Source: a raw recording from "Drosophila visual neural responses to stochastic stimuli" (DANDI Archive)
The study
The authors alter ion channel expression or block synapses in single cell types of the fly motion-detection circuit, and image T4 (light-edge) and T5 (dark-edge) direction-selective neurons to ask how input timing relates to speed tuning.

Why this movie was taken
It is one of many recordings, not chosen for what it shows. By its label (T4T5_GC6f_Mi1) it is a genetic control: Mi1 driver with no manipulation, in a living female. T4 and T5 express GCaMP6f, brighter as calcium rises. Left: fluorescence, fixed contrast. Right: dF/F against each pixel's 25th percentile in this clip, linear from -44.4% (black) to +396.6% (white), dim pixels damped. The clip covers 0 to 59.69 s, the first 780 of 12762 raw frames, 4 averaged per frame (about 0.31 s apart, assuming 13 Hz; the series header says 3 Hz). Visual stimuli were used in the session, but their content and timing here are not stored. Scale not recorded; orientation may be rotated or mirrored. Stored frames appear motion-corrected; 60 raw frames shifted by over 8 px were moved back, so black margins and jumps can occur. Stripes or uniform flicker are probably stray stimulus light. Bleaching is uncorrected.

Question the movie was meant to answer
Does calcium signal in T4 and T5 neurons change during the clip, and if so where, when and for how long?

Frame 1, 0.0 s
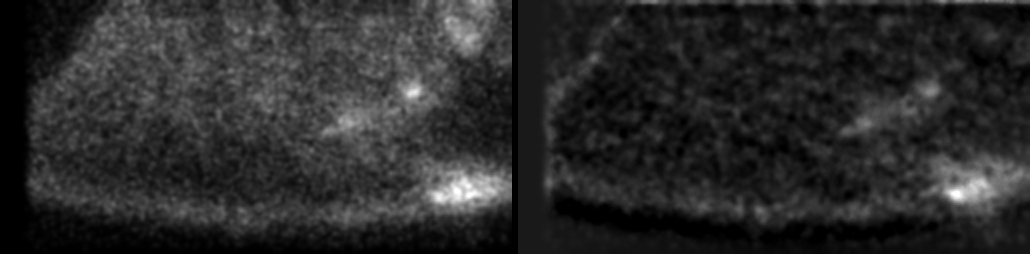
T4 and T5 are the fly's first direction-selective neurons for bright and dark edges. From other work, T4 dendrites in the innermost medulla layer compare differently timed inputs from columnar cells, including Mi1, while T5 dendrites do the same in the first lobula layer with Tm inputs (PMC6338461). Both send axons to four lobula plate layers, each tuned to one of four directions of motion (PMC5582866). Depolarisation opens calcium channels, so GCaMP6f brightens where dendrites or terminals are active. The study asks whether the timing of these inputs sets speed tuning; this control fly carries the Mi1 driver without manipulation, so its responses should approximate normal physiology.

At the start, most of the labelled neuropil rests at low calcium: the broad field is dim and close to its own baseline. The exceptions are a compact patch in the thin labelled band, at its end beneath the dark gap and near the top of the dF/F scale at its core, and a weaker oblique streak inside the neuropil, ending in a bright spot. These are probably groups of T4/T5 processes already active, perhaps driven by a stimulus passing through their receptive fields, though one frame cannot show a rise. The dark rim under the tissue suggests it sits slightly displaced from its later position, which could inflate signal at bright edges. The layers and T4 versus T5 cannot be distinguished here.

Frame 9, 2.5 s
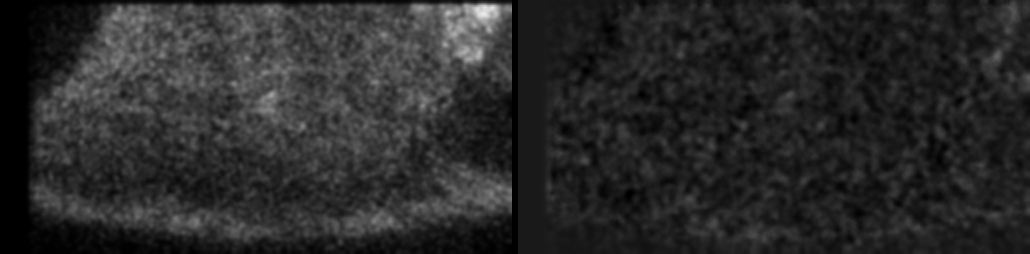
The T4/T5 processes that were active at the start return to low calcium, so the first frame caught the tail of a response rather than permanently bright tissue. In the gap-side end of the band, the patch loses more than a third of its dF/F by 0.3 s and over half by 0.6 s, and is near baseline by about 1.2 to 1.5 s. The oblique streak inside the neuropil is faint by 0.3 s and then gone. The labelled band itself stays visible at its resting brightness.

A fall with a half-time of roughly half a second fits depolarisation ending, calcium channels closing, and pumps and exchangers clearing calcium, with GCaMP6f unbinding further slowing the visible decay. The drive probably ended as a stimulus left these receptive fields, but its timing is unknown. The tissue also shifted early on, so a change of focal plane could contribute, although loss confined to two sites favours calcium.

Elsewhere the neuropil stays quiet. The bright body beside it shows little dF/F, so it is probably strongly labelled rather than newly active.

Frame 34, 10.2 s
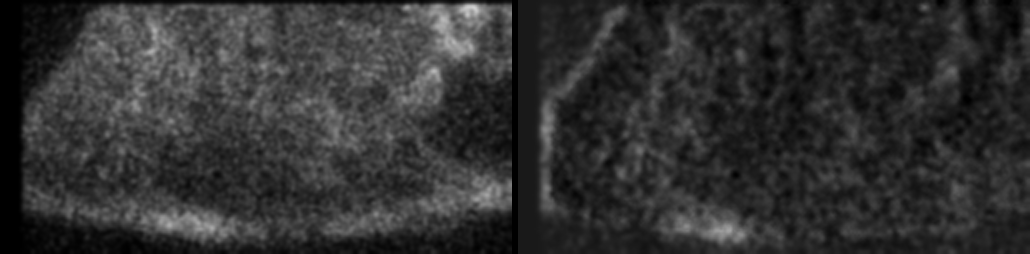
T4/T5 processes in the thin labelled band bordering the neuropil go through two separate rises in calcium. The first starts weakly by 3.7 s in one short stretch, is strongest of the sampled moments at 6.2 s, is mostly gone by 7.7 s and is back at baseline by 8.9 s. At 10.2 s a broader stretch is active, partly overlapping the first but centred farther along the band, toward its middle. The tissue has shifted slightly the other way, so displacement alone does not explain the new position.

Because T4/T5 are retinotopic, the change in site probably means that drive reached neighbouring columns, though two episodes do not prove a moving stimulus. Weaker strands across the neuropil and a spot beside the bright body also brighten at 10.2 s, suggesting wider recruitment, although a focal shift could contribute. The sharp rim along the tapering side follows tissue displacement, so it is not calcium.

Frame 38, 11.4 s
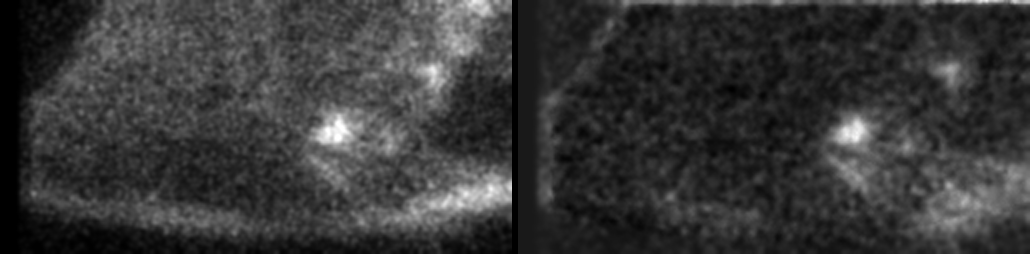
T4/T5 processes at new sites are driven while the earlier response fades. The mid-band stretch active at 10.2 s weakens gradually, still holding over half its peak at 11.1 s and about a third of it at 11.4 s. At 11.1 s, calcium rises abruptly in a small crescent inside the neuropil and at the gap-side end of the labelled band. By 11.4 s the crescent is only a faint remnant; a larger, stronger patch with an oblique streak is active farther from the dark gap, and the band response has spread toward its middle.

Both sites shift the same way along the tissue within 0.3 s, while the tissue moves far less. This suggests drive reaching successive retinotopic columns, with the patch probably dendrites or axons of the cells sharing that input. Background light outside the tissue has begun to rise, as it does at this time in other control recordings. It is probably stray display light, so the drive is probably a bright edge entering view. The crescent's rapid loss may be partly a focal change. The spot beside the bright body is also clearer now, strengthening the case for activity there.

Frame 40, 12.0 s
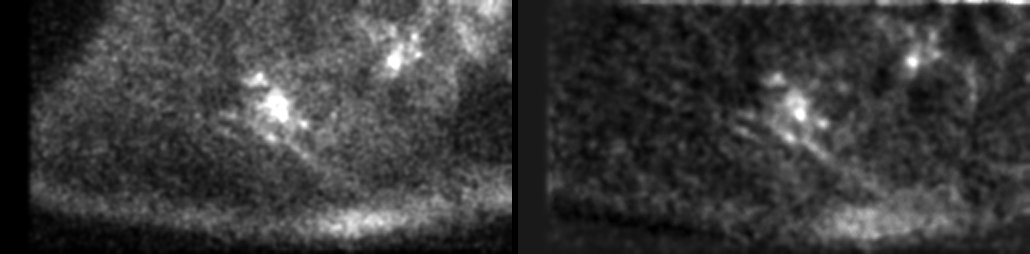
Calcium activity sweeps on through T4/T5 processes, moving the same way at three sites. From 11.4 to 11.7 s the inner patch, the spot beside the bright body and the active stretch of band all advance away from the dark gap. By 12.0 s the patch and band response have gone further, while the spot stays about where it was. The tissue edge drifts slightly the opposite way, so displacement cannot explain the advance, which strengthens the earlier idea of drive crossing successive retinotopic columns, probably from a moving stimulus.

At 11.7 s calcium is also high along the oblique streak, which runs from the patch nearly to the active band. This suggests neurites linking two compartments of the same cells, perhaps dendrites and axon terminals, though continuity is not proven. By 12.0 s its band-side end has faded and the band response is weaker and more diffuse, while beaded spots in the patch, possibly varicosities, remain strong. A focal shift could contribute to the fading.

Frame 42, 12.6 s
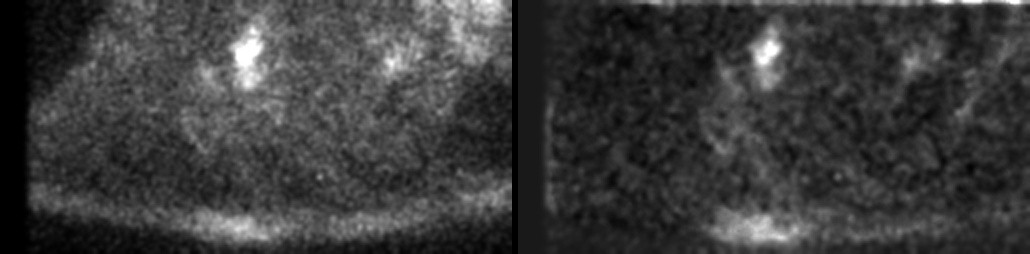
T4/T5 activity continues to pass from one group of processes to the next, and the band and inner neuropil stay in step. The active stretch of band advances farther from the dark gap at both steps, leaving only a faint trace where it was at 12.0 s, and is again compact and strong by 12.6 s. It therefore renews at new sites, so the weakening noted at 12.0 s was not the end of the response.

Inside the neuropil, the beaded patch and its streak are largely gone by 12.3 s. A compact core replaces them, then a larger, two-lobed one lies still farther from the band by 12.6 s, with a weaker tail behind it that is probably decaying calcium. Tissue drift is much smaller than these moves. The differing paths suggest two retinotopic maps with different orientations, perhaps a dendritic layer and an axon-terminal neuropil.

The spot beside the bright body holds its place and weakens by 12.6 s.

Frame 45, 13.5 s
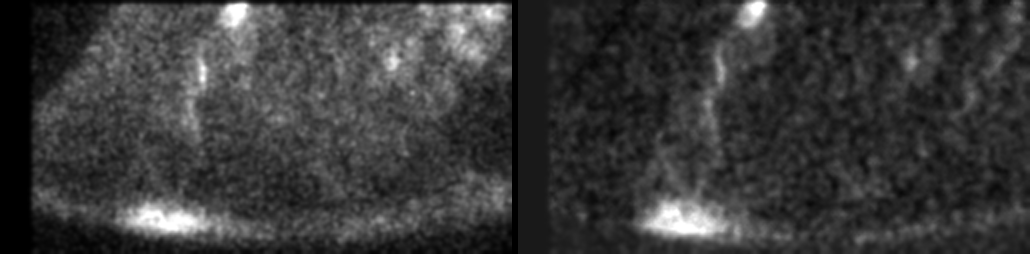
T4/T5 activity keeps advancing in both compartments, and now the thin processes between them light up too. In the labelled band, the active stretch moves farther from the dark gap at each step, overlapping its previous position and brightening by 13.2 to 13.5 s, with a weaker trailing flank that is probably calcium still being cleared. The inner response becomes a beaded column at 12.9 s, then a compact core that reaches the edge of the imaged field, so its full extent is lost. Tissue drift is far smaller than the band's advance.

A single straight fibre is active at 12.9 s, a leaf-shaped pair at 13.2 s, and by 13.5 s a chain of segments runs from the core toward faint strands meeting the band. This strengthens the idea of neurites joining two compartments, possibly T4 axons linking dendrites in the band to lobula plate terminals, though the path has gaps. Their changing shape suggests different cells taking turns, but focal shifts could contribute.

The spot beside the bright body persists weakly in the same place.

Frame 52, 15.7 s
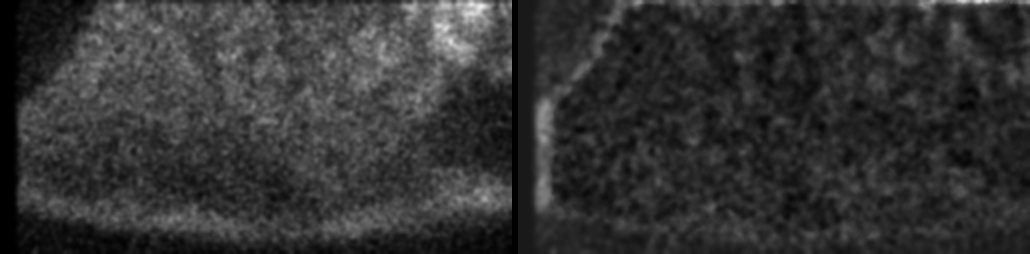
The travelling wave of T4/T5 activity ends, and the neuropil returns to rest. In the labelled band, the active stretch creeps a little farther to 13.8 s, already slightly weaker, and then fades where it is: well under half its peak by 14.5 s and near baseline by 15.1 s. The band beyond it never lights up, so drive stopped recruiting new columns.

The decay takes about a second, which fits calcium clearance and GCaMP6f unbinding without renewed input. Background light outside the tissue rose during the wave and now stays high. If this is stray display light, a bright edge crossed and left the scene bright. The cells then fall silent although the light remains, as expected of T4 neurons, which respond to moving brightness increments rather than steady luminance (PMC5582866).

The inner core dims in parallel, although part of it may have left the imaged field. The connecting neurites remain faintly active at 14.2 s, reaching the fading band, which modestly supports a link between compartments. The spot beside the bright body outlasts both, still visible at 14.8 s and lost by 15.1 s. The labelled band stays in view at resting brightness, so displacement alone does not explain the silence; the bright rims at 15.4 to 15.7 s follow tissue movement.

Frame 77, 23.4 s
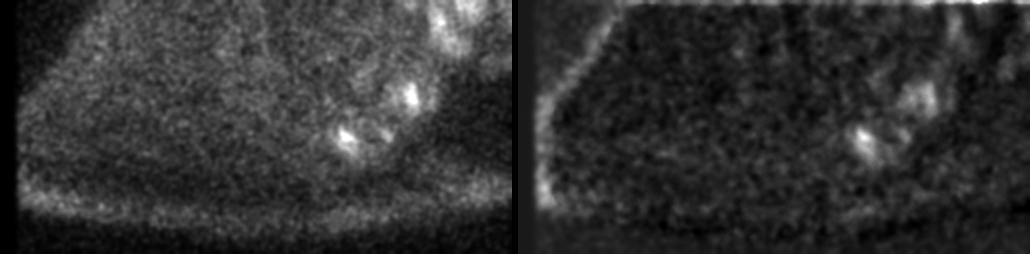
After a short rest, T4/T5 processes respond at two separate sites. From 16.6 s calcium rises at the end of the labelled band away from the dark gap, with faint oblique strands in the neighbouring neuropil. The response peaks near 17.5 s, is weaker at 18.2 s, confined mostly to the tip by 19.7 s and near baseline by 22.2 s, so local drive was probably prolonged or repeated. Because this stretch lies beyond where the wave stopped, its earlier silence probably meant missing drive, not unresponsive cells.

At 22.8 s a spot appears along the neuropil margin facing the gap, next to the bright body. It is strong by 23.1 s, and by 23.4 s a cluster of compact spots extends along the margin toward the band. They are probably axonal varicosities newly receiving drive. The band stays almost quiet, unlike during the wave. Background light, high since the wave, has started to fall, as it does at this time in other control recordings, so the drive is probably a dark edge. That would favour T5 terminals, with T4 dendrites in the band left silent. The rims along the tapering side still follow displacement.

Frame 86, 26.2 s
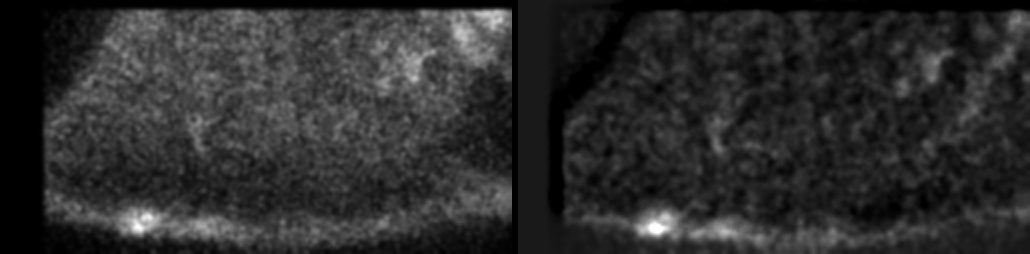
A second wave of T4/T5 activity crosses the inner neuropil in the same direction as the first, so the cluster at 23.4 s was its leading part. A beaded group advances away from the dark gap, along nearly the same track as the first wave, and reaches the far edge of the imaged field by 25.2 s. It is nearly gone by 25.8 s. This time a strip just inside the tapering margin is active too: its response starts near the margin's lower, band-side end at 24.0 s and runs along it to the opposite end by about 25.2 s. That travel is separate from the displacement rim. Thin fibres light up between this strip and the inner group.

The labelled band gives only a weak, stationary response near its middle at 24.6 to 25.2 s. With background light falling, the wave is probably driven by a dark edge and carried by T5: dendrites in the marginal strip, probably the first lobula layer, and terminals in the inner neuropil, probably the lobula plate. T4 dendrites, probably forming the band, would not be driven.

At 25.8 to 26.2 s the band becomes active far from the gap, strongly at one compact site and weakly beside it, with a branched neurite and the spot beside the bright body. It does not travel with the wave, so this is probably fresh, local drive.

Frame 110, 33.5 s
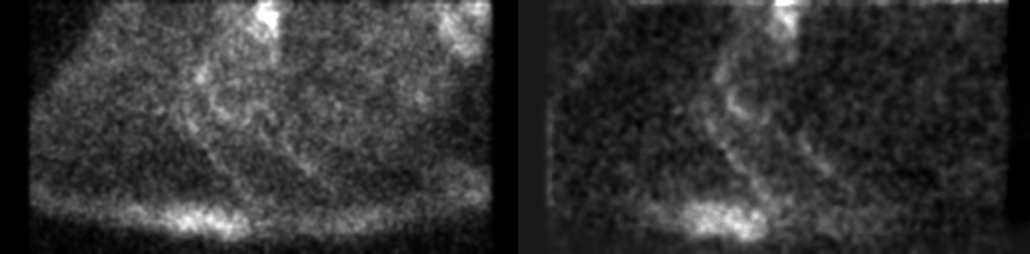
T4/T5 processes finish the band response, respond steadily at two new sites, and then start a wave in the reverse direction. The far band site is weaker at 27.4 s and near baseline by 28.6 s. From about 28 s calcium is up in a cluster deep in the inner neuropil and in a stretch of band nearer the dark gap. Both hold roughly their places for three to four seconds, unlike the waves, so drive was probably sustained or repeated locally. The band stretch is weak by 32.3 s, as a second inner spot appears.

At 32.6 s a new band response starts far from the gap, and by 33.5 s it has moved strongly toward the gap, many times farther than the tissue drifts. Background light is rising again, so a bright edge moving the opposite way is the likely drive, and T4 dendrites in the band respond.

By 33.5 s a strong core lies at the edge of the imaged field, and beaded, curved neurites run from it to the band patch. This is the clearest support yet for neurites linking the compartments, probably T4 axons joining dendrites to lobula plate terminals, though small gaps and overlapping cells leave continuity unproven. A second, roughly parallel fibre suggests that neighbouring cells share the drive.

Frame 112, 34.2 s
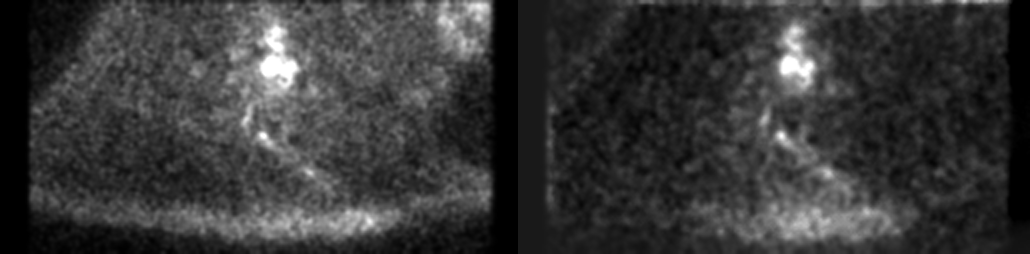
The reversed wave of T4/T5 activity continues toward the dark gap in both compartments at once. In the labelled band, the compact patch at 33.5 s becomes broader and dimmer at 33.8 s. By 34.2 s the active stretch is centred nearer the dark gap, with only weak calcium left behind. The inner response enters from the edge of the imaged field and moves toward the band, forming a strong two-lobed cluster by 34.2 s. Tissue drift is far smaller.

Because band and inner response reverse together, they probably share one retinotopic drive, such as an edge moving the opposite way. Inside the neuropil, the response now follows a separate track, parallel to that of the earlier waves and nearer the bright body. From other work, cells preferring opposite directions end in different lobula plate layers (PMC5582866). The shift of track therefore probably marks T4 terminals of an oppositely tuned subtype in another layer, although which layer cannot be told.

The connecting neurites switch too: the curved route fades, several faint strands appear at 33.8 s, and the fibre nearer the gap becomes strongly active, leading to the new band stretch. Neighbouring cells are therefore probably taking turns, although a break below the cluster leaves continuity unproven.

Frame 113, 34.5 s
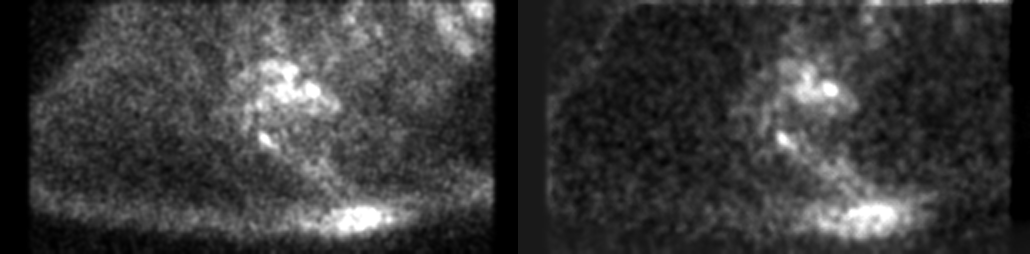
T4/T5 calcium keeps sweeping toward the dark gap, and the labelled band's response sharpens as it goes. The broad, moderate activity seen at 34.2 s gives way to a compact, much stronger patch at its gap-side end, leaving only weak signal behind. This renewal at the leading side, as in the first wave, fits drive concentrating on new retinotopic columns while the previous ones clear calcium. A focal change could add to the sharpening.

Inside the neuropil, the two-lobed cluster becomes an arc of beaded spots shifted toward the gap and the band, with its strongest spot on the gap side. These are probably varicosities of the next cells recruited.

One bright spot on the connecting fibre stays almost in place, so tissue drift is small. Below it, the narrow beaded fibre is replaced by several faint strands converging on the band patch, suggesting a bundle of neighbouring neurites. A weak curve now partly bridges the break below the cluster, modestly strengthening the case for a link between compartments.

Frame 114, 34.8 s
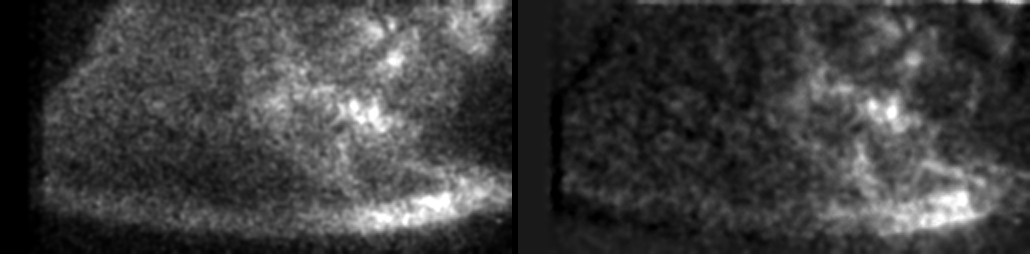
T4/T5 calcium keeps sweeping toward the dark gap in both compartments. In the labelled band, the compact patch at 34.5 s has given way to a longer active stretch, strongest nearer the gap and weaker behind, where calcium is probably still clearing. The inner arc has dimmed to a faint trail behind a small paired-spot core, which lies nearer both gap and band. The tissue has shifted the same way, but by only a fraction of these advances, so drive is probably still recruiting successive retinotopic columns. The shift may exaggerate the band's breadth and the thin oblique line beside it.

The bright spot on the connecting fibre is gone, and a fainter strand nearer the gap now runs from near the core toward the band. This fits neighbouring cells taking turns, although a focal change could swap visible fibres. Spots near the bright body also brighten, suggesting that this site, active in earlier episodes, is being driven again.

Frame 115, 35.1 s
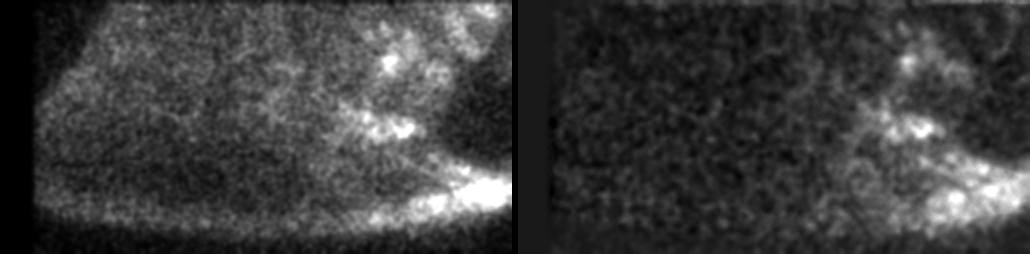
T4/T5 calcium keeps advancing toward the dark gap, although the tissue has now slipped slightly the other way. Displacement therefore cannot be carrying the response, and the caution at 34.8 s about shared movement matters less for its direction. In the labelled band, activity spreads to the stretch just beneath the gap and reaches the edge of the imaged field, while the rear of the previous stretch dims. The inner paired spots give way to an elongated, beaded core nearer the gap margin. The two compartments are still moving in step, as expected if one drive is crossing their shared retinotopic map.

The connecting strand seen at 34.8 s is gone. Scattered spots and short strands now lie between the core and the band, nearer the gap, probably neurites of the next cells in turn. The spots beside the bright body stay active and are joined by a weak arc toward the gap, supporting renewed drive there. The band's breadth may be partly focal, because tissue movement brings bright, previously hidden processes into view.

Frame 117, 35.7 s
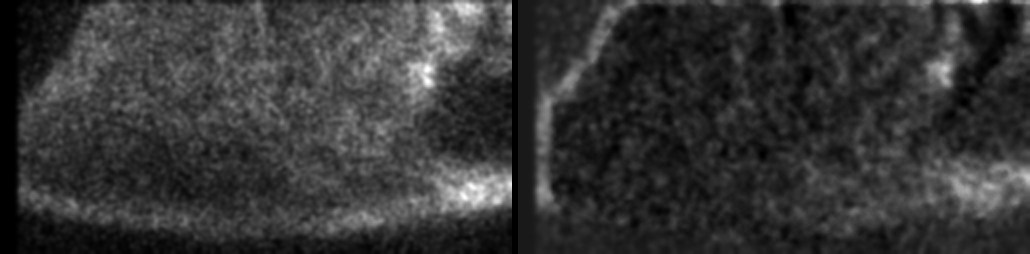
The reverse sweep is ending in most T4/T5 processes, with one late site still driven at the neuropil margin. The inner beaded core falls to a faint remnant within 0.3 s and is gone by 35.7 s, with no new core ahead of it at the gap margin. In the labelled band, the gap-side stretch loses its compact peaks and becomes weaker and more diffuse, but remains above baseline. This fits calcium clearing without renewed input, although the band's response may also be continuing beyond the imaged field. The core's rapid loss may be partly focal, because the tissue slips farther away from the gap.

Beside the bright body, the spots active at 35.1 s fade while the weak arc on their gap side gives way to a compact bright spot. That spot moves toward the gap against tissue drift, so drive probably passed to neighbouring processes there; it then holds its place to 35.7 s. As in the first wave, this site outlasts the inner core. The rim along the tapering side is displacement.

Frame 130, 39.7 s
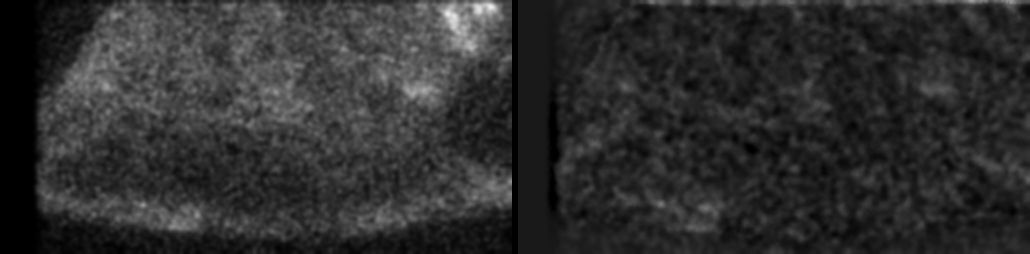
The T4/T5 processes complete their return to rest after the reverse sweep. In the gap-side labelled band, calcium is clearly lower by 36.3 s, faint by 36.9 s and near baseline by 37.5 s, while the tissue hardly moves. This gradual loss fits calcium clearance and GCaMP6f unbinding once drive ends, and makes a focal change an unlikely main cause. The spot beside the bright body is still compact at 36.3 s, weaker at 36.9 s and lost by 37.5 s, again slightly outlasting its neighbours. Both compartments are quiet through 38.5 s.

By 39.1 s a small group of processes just inside the gap-facing margin becomes active, slightly deeper than that spot. It moves only with the tissue to 39.7 s and weakens in dF/F, so this is probably brief, local drive rather than a sweep. A weak stretch of band far from the gap also appears at 39.7 s, but the tissue shifts at that moment, so focus could contribute. The tapering-side rim vanishes with this shift, confirming it was displacement.

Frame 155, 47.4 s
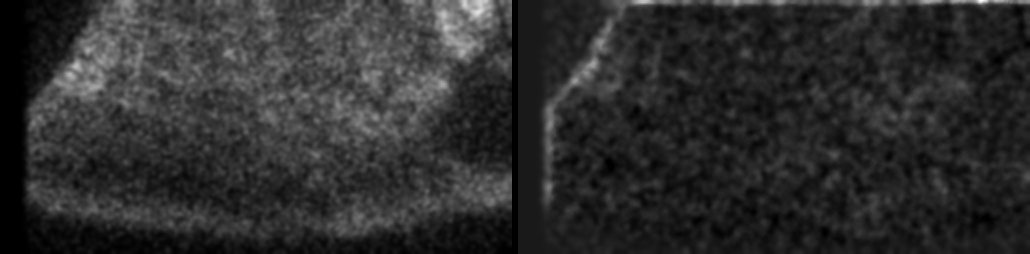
T4/T5 processes respond locally and then carry a fourth wave, this time through the inner neuropil and the tapering margin while the band stays silent. The weak band stretch seen at 39.7 s becomes a compact, clearly brighter patch at 40.9 s and is near baseline by 42.2 s. A patch in the marginal strip and a thin oblique neurite running inward from it are active alongside, perhaps T5 dendrites and an axon. At 43.7 s one small spot lights up near the site active at 39.1 to 39.7 s.

From 44.9 s thin neurites light up near the edge of the imaged field, and by 45.8 s a strong inner core lies there. It moves toward the band and the dark gap at 46.2 to 46.5 s, then lies much nearer the gap at 46.8 to 47.1 s, far beyond tissue drift. The marginal strip sweeps in step, from its far end at 45.8 s toward its band-side end by 46.8 s, the reverse of its travel at 24 to 25 s. Background light is falling again, so the drive is probably a dark edge moving the opposite way, carried by T5 dendrites and terminals. The inner track matches that of the previous reversed wave, so T4 and T5 cells with the same preferred direction probably end in the same layer.

By 47.4 s the inner response is faint and the strip is weakening. The sharp rims follow displacement.

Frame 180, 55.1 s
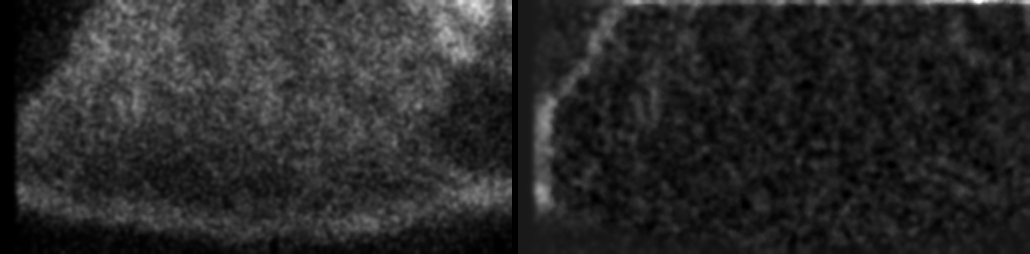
T4/T5 processes finish the fourth wave and then stay close to resting calcium, in the longest quiet stretch of the clip so far. At 47.7 s a compact spot lights up at the gap-facing margin, ahead of where the inner response was last strong. It weakens by 48.3 s, so it is probably the end of the wave toward the gap. The patch in the marginal strip fades over the same second and is back at baseline by about 50 s. The labelled band does not respond, as expected if this wave is carried by T5.

From about 50 s to 55 s neither the band nor the inner neuropil shows a clear response, although both remain in view at resting brightness, so loss of focus is an unlikely explanation. Background light has settled at its low level. Drive was therefore probably absent, as in a steady dark interval between moving edges.

At 55.1 s two short, faint, roughly parallel strands appear a little inside the tapering edge. They may be neurites starting to respond, but the tissue has shifted and a focal change could also reveal them. The strengthening rims along that side follow displacement, not calcium.

